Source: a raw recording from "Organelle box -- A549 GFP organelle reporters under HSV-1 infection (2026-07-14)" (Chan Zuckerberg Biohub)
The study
Live A549 human lung adenocarcinoma cells, each well carrying one GFP-tagged organelle marker, are left uninfected or given mCherry-tagged herpes simplex virus 1 (HSV-1) at MOI 3 and imaged on a spinning-disk confocal.

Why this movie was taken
It is one of many fields in a systematic collection, not chosen for what it shows; it may be uneventful. This is an infected field, well D2; uninfected wells A2 and B2 carry the same marker. Top left: GFP, listed as EDC4 (P-bodies), but the name is doubtful: the pattern matches ATG101 (autophagosome formation sites) on other plates, so lines may have been swapped. Top right: label-free phase, one plane. Bottom left: viral mCherry, which marks infected cells, one plane. Bottom right: Hoechst (DNA), one plane. Six frames, at 0, 3, 6, 9, 12 and 15 h after virus was added; 0.351 µm per pixel. GFP is a maximum projection that may not span the whole cell depth. Fluorescence is reduced in size, with fixed contrast and gamma 0.7; the brightest parts can saturate. Bleaching, drift and focus are uncorrected. Cells can move, divide or detach unseen between frames.

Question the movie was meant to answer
Do the GFP pattern, cell shape, nuclear DNA stain and viral mCherry change over 15 h after virus is added, and if so when and in which cells?

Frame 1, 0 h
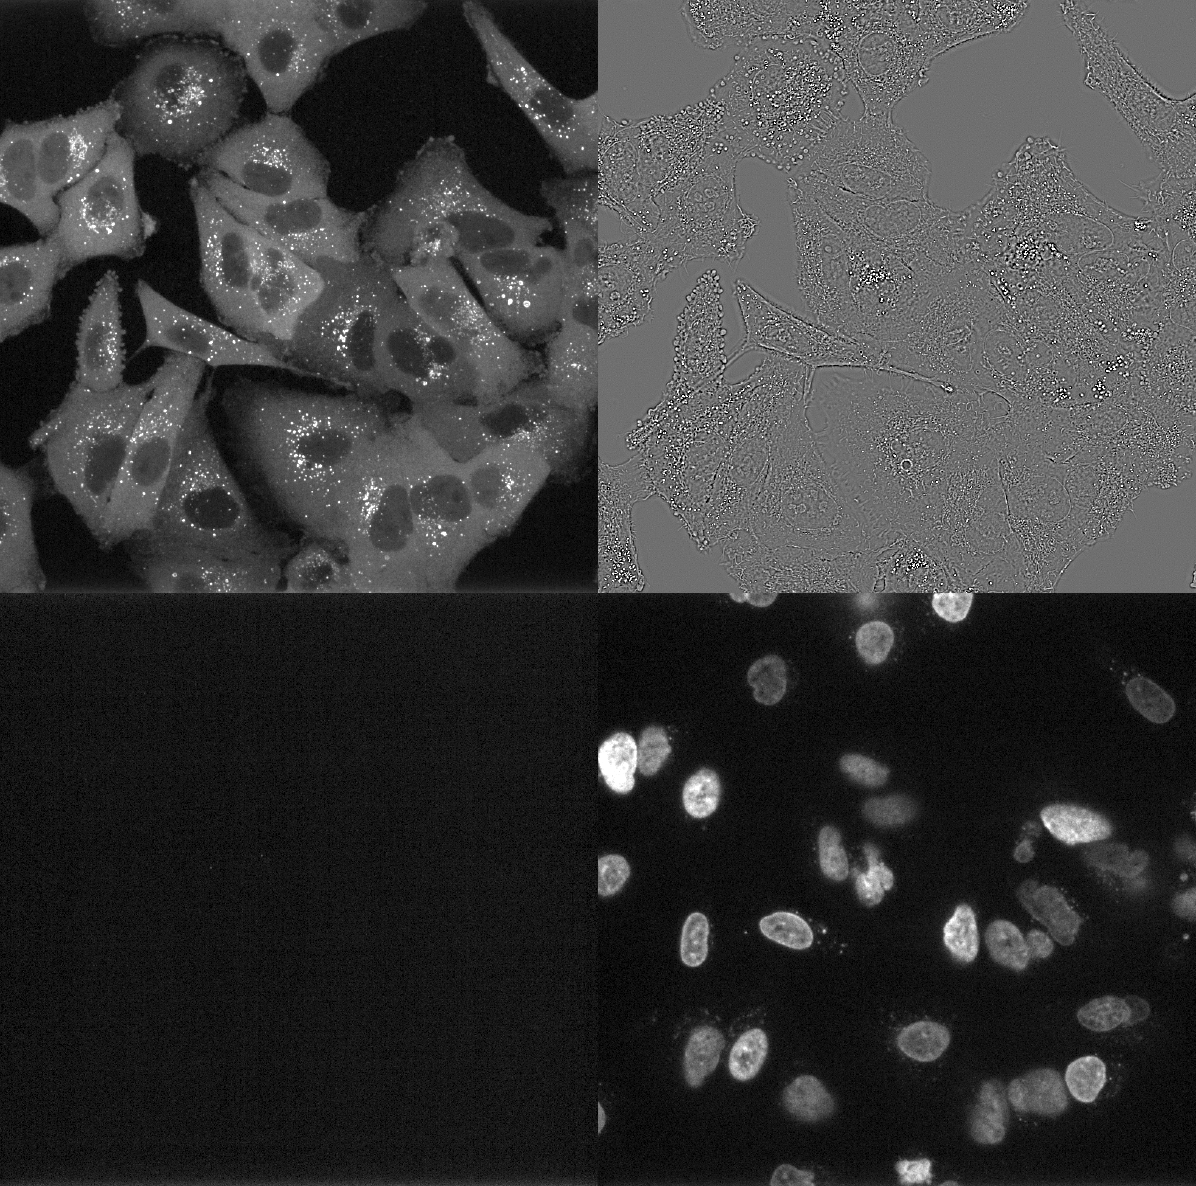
These A549 lung epithelial cells are at baseline, with HSV-1 just added and no viral gene expression detectable: the mCherry channel is dark. The cells are mostly spread and attached, many in contact with neighbours. Their nuclei are mainly smooth ovals with textured chromatin, though a few are lobed or accompanied by smaller DNA bodies, so irregular nuclei here predate any viral effect.

The GFP-tagged protein occupies two pools: a diffuse cytoplasmic one, largely excluded from nuclei, and bright puncta crowded beside the nucleus. P-bodies are compact RNA–protein condensates without a lumen, usually scattered through the cytosol. The juxtanuclear clustering and a few large, ring-like bodies therefore suggest a membrane-associated compartment, fitting the doubt about the EDC4 label, but do not prove ATG101, which acts in the ULK1 complex that starts autophagosomes. Puncta number and size already vary between cells.

In other work, HSV-1 capsids travel along microtubules to the nucleus, where viral genes are expressed in waves and replication compartments displace host chromatin. The virus also degrades host mRNA and, through ICP34.5, restrains Beclin-1-dependent autophagy, so either marker could respond. At MOI 3, about 95% of cells should receive virus if delivery is random, though probably not synchronously.

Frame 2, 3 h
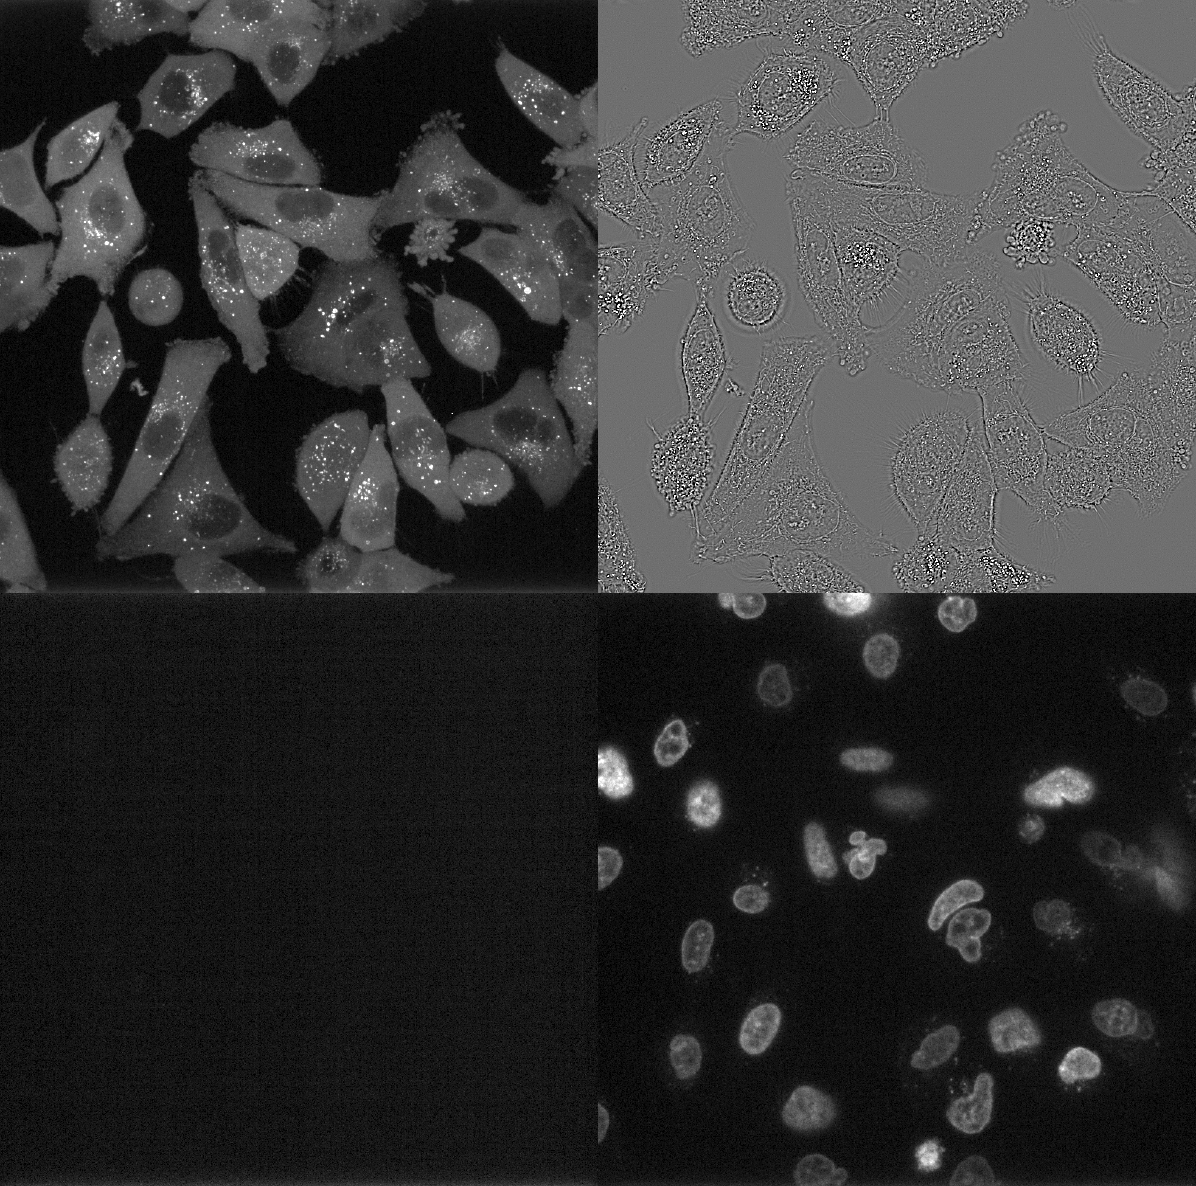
The A549 sheet is losing spread area and cell–cell contact before any viral mCherry is detectable. Cell cover falls from about 67% to 52% of the field; broad cells near the centre and lower edge have become narrower or compact, gaps have opened between them, and thin processes, probably retraction fibres, project from several margins. One cell is fully rounded but has a small oval nucleus without condensed chromosomes, so it is not in metaphase. Cells in fields from two uninfected wells spread further over the same interval, so the retraction is linked to adding virus, and very early infection weakening adhesion or remodelling actin becomes the likelier cause. Whether those wells also received a mock addition is unknown, so the inoculum itself is not excluded.

The GFP puncta persist. Some cells keep juxtanuclear clusters, while others have fewer or more scattered puncta, partly because rounding projects thicker cytoplasm.

Several nuclei now show sharper rims and somewhat darker interiors, though none is yet clearly hollow. Uninfected nuclei show no such shift, so early chromatin displacement is possible, but rounding also changes where the optical plane cuts a nucleus. The multilobed nucleus was already abnormal at 0 h. The small, heavily blebbed cell, probably dying, also has a precursor there, so its decline probably began independently of infection.

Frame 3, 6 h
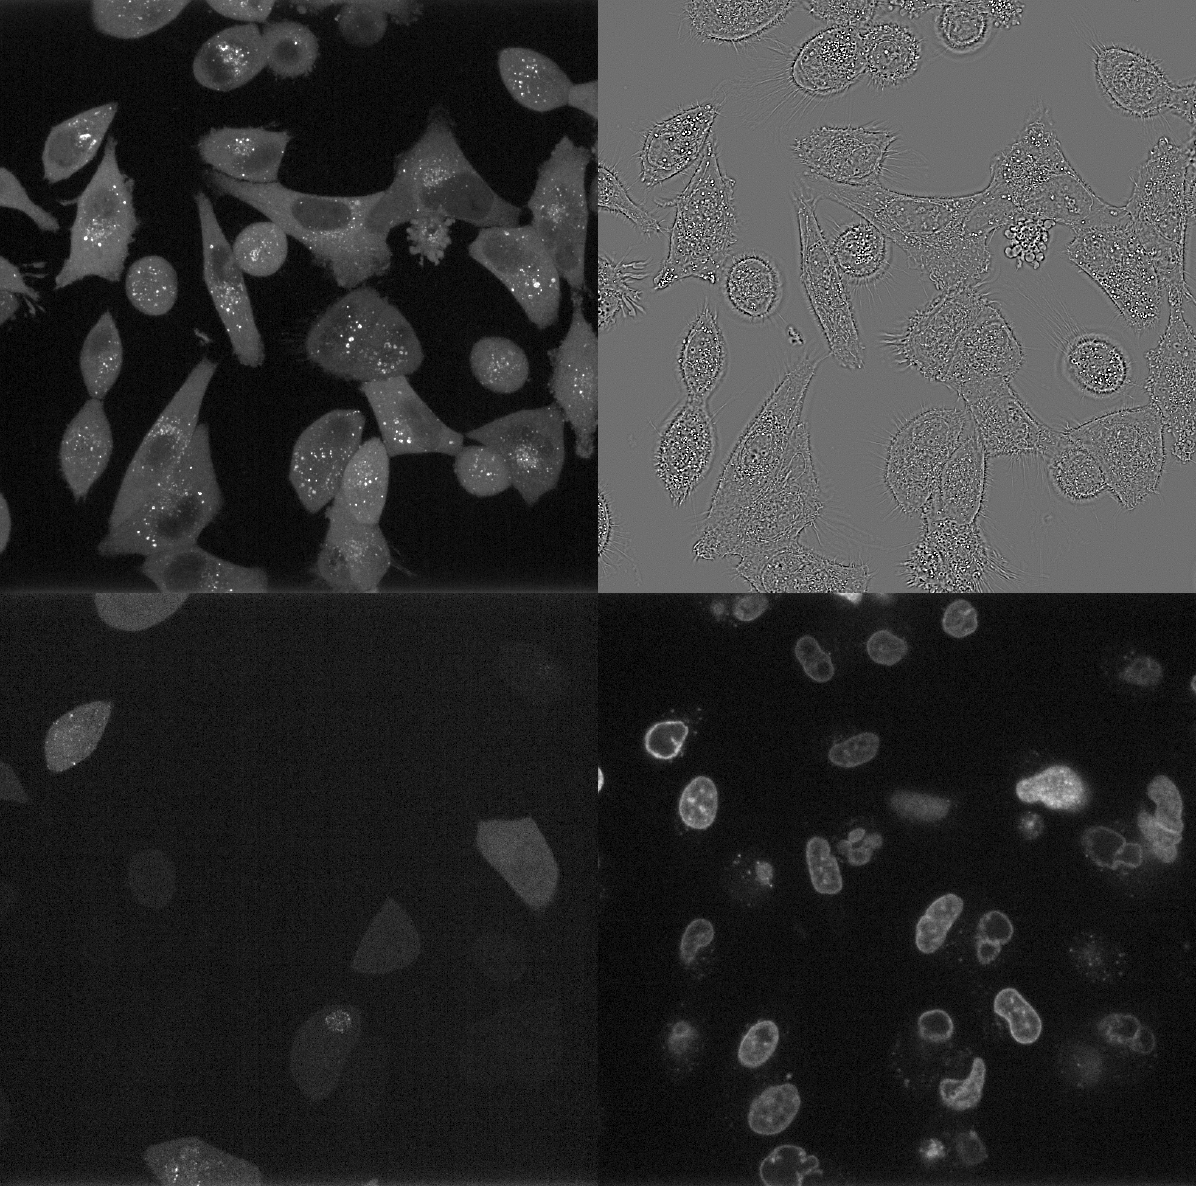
Viral protein synthesis has become detectable, but only in some A549 cells. About eight, one of them a large cell cut off at the upper edge, clearly contain mCherry at differing levels, and about four more are barely above background, so infection is not synchronous. The signal is already nuclear as well as cytoplasmic: two cells, one central and one at the lower edge, concentrate granular mCherry inside their nuclei, probably in replication or assembly sites, and in the brightest spindle-shaped cell the hollow nucleus holds about a third more mCherry than its cytoplasm.

The clearest mCherry-positive cells tend to have hollow nuclei with Hoechst confined to a rim, while several spread, mCherry-negative neighbours keep textured chromatin. In the central pair, only the cell with the hollow nucleus expresses mCherry. Clearly hollow nuclei are absent from the uninfected fields, so chromatin displacement by viral replication is likelier than a focus change.

Cells continue to retract and round, including mCherry-negative ones, while uninfected cells keep spreading; rounding therefore probably precedes detectable mCherry. The cell already round at 3 h stays round and is now faintly positive.

GFP puncta persist in both groups. The brightest mCherry cell has a dense juxtanuclear aggregate, but other positive cells keep discrete puncta, so no consistent response is evident.

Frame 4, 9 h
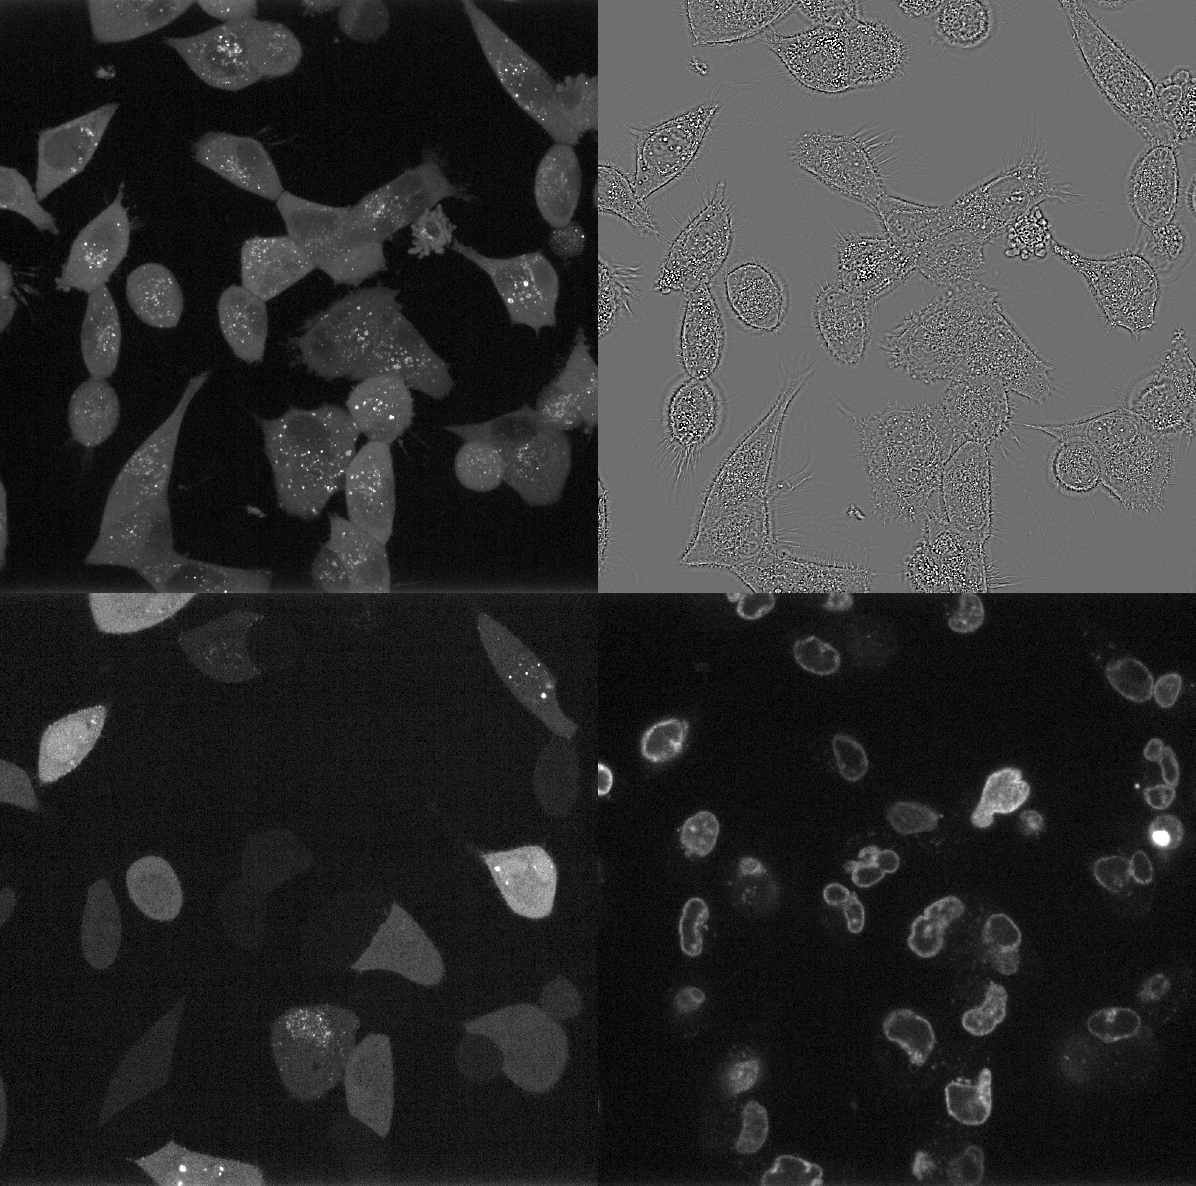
Viral protein production is accelerating and becoming visible in more A549 cells: roughly twice as many contain mCherry as at 6 h, and mean mCherry over the cells rises nearly fivefold. Levels remain very unequal, consistent with staggered entry or expression. In the central cell with intranuclear mCherry granules, the nucleus nearly doubles in cross-section and the granules occupy much of it, suggesting expanding replication or assembly sites, though the optical plane may have moved. In the bright spindle-shaped cell, mCherry fills the hollow nucleus to about 1.5 times the surrounding cytoplasm. Brighter foci in the elongated upper-right cell and the bright cell below it lie mainly at or just inside the nuclear rim, perhaps clustered virus particles or protein aggregates.

Chromatin margination is spreading but incomplete: about a third of measurable nuclei are clearly hollow. One elongated cell near the top has a newly hollow nucleus without detectable mCherry; no comparable nucleus appears in the uninfected fields, so nuclear reorganisation can probably precede visible reporter. A small mCherry-negative cell near the right edge contains compact, very bright DNA, suggesting death, but not its cause.

Rounding is not uniform: spindle-shaped cells compact, while the granule-bearing and central cells spread.

GFP responses diverge: one strongly positive cell loses its dense juxtanuclear aggregate, whereas another keeps large, partly ring-like bodies. Viral load alone therefore does not predict the pattern.

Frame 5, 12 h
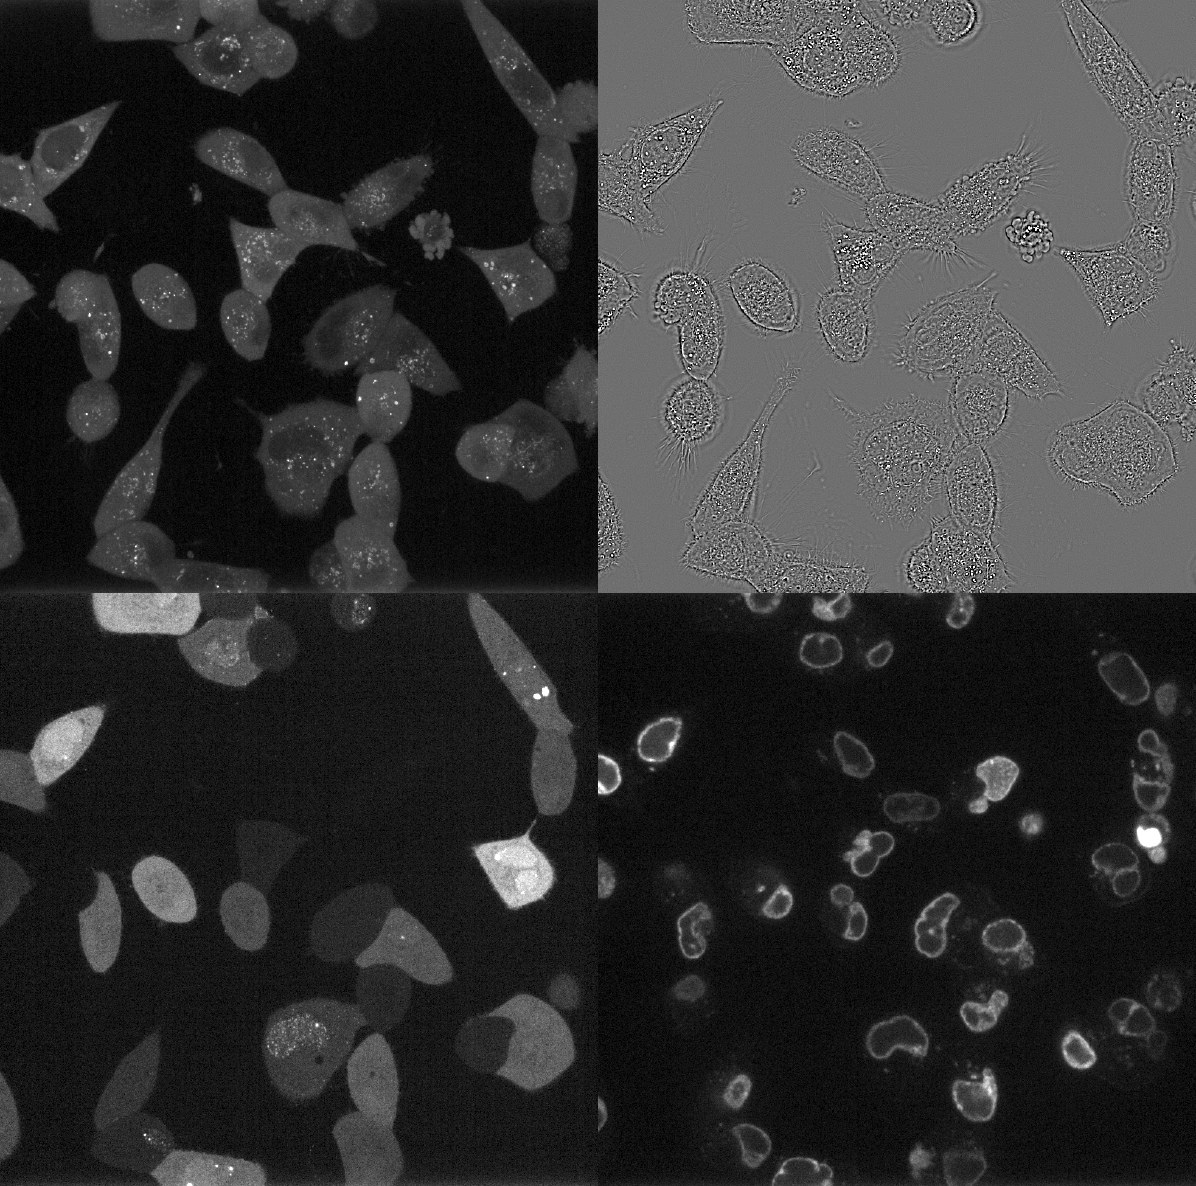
Chromatin margination now becomes the common state: about two-thirds of measurable A549 nuclei are clearly hollow, up from about a third at 9 h, while uninfected fields still show none. Viral protein increasingly occupies the space. In the bright cell on the right, mCherry now fills both nuclei to about 1.3 times its cytoplasm, after near-equality at 9 h; the spindle-shaped cell's nucleus was already filled and stays so. This is as expected if replication or assembly compartments occupy the interior chromatin has left. The granule-bearing cell's granules now pack much of its kidney-shaped nucleus, and granular signal is newly distinct in two more weakly positive cells.

Reporter switches on in further central and lower cells, from late expression or later entry. The elongated cell flagged at 9 h keeps its hollow nucleus without detectable mCherry, so either its reporter lags long behind or its infection is not expressing the tagged protein.

Many margins are smoother, and long processes have shortened. Two overlapping pairs have resolved into separate cells without evidence of division.

GFP puncta are dimmer, in mCherry-negative cells too, but not clearly finer or sparser per cell area. Their amplitude has nearly halved since 0 h, against a fall of up to about a quarter in uninfected fields. Bleaching can account for part; rounding, focus or infection may explain the rest, but a field from another infected well shows little fall.

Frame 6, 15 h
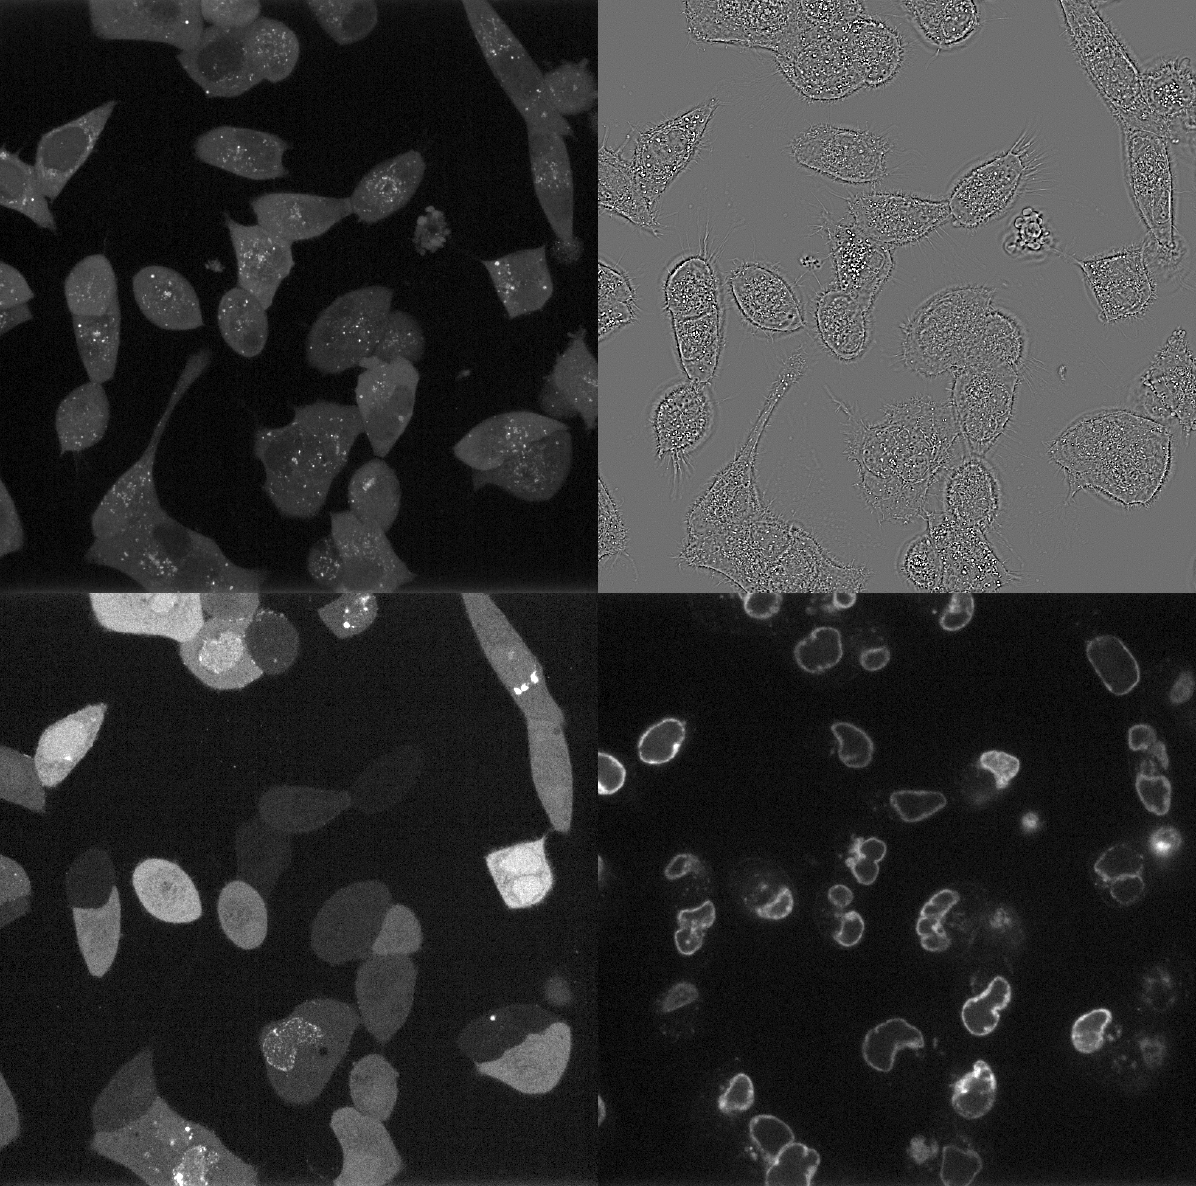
Two touching infected A549 cells at the lower edge now appear to have fused. At 12 h one held about seven times as much cytoplasmic mCherry as its neighbour, with a sharp border. At 15 h the border is gone in mCherry, GFP and phase, the bright cell's cytoplasm has lost about a quarter of its signal while the dim one's has risen about fivefold, and both sit at nearly the same level with two nuclei close together. Mixing of cytoplasm explains this convergence better than rising expression; viral glycoproteins such as gB are the probable fusogens. Other touching cells keep sharp mCherry differences, so fusion is local.

Elsewhere infection seems to move toward assembly, though not in step. In the kidney-shaped nucleus, mCherry granules trace more of the nuclear edge as well as the interior. Near the top, a granular nucleus fills with bright mCherry, and puncta become more numerous along the border with its rounded neighbour. The large foci along the nuclear rim of the elongated upper-right cell enlarge, probably virus clusters or aggregates. Particles gathering at the nuclear envelope and cell contacts would fit, but the tagged protein is unidentified, so release is unproven.

A central cell with a partly hollow, mCherry-negative nucleus at 12 h is now weakly positive and fully hollow, but its right-hand neighbour becomes faintly positive while much of its chromatin stays dense, so the order is not fixed. The cell flagged at 9 h remains negative.

GFP puncta dim further, without a clear shared response to viral load. Most cells remain attached, so infection has not yet caused widespread lysis.

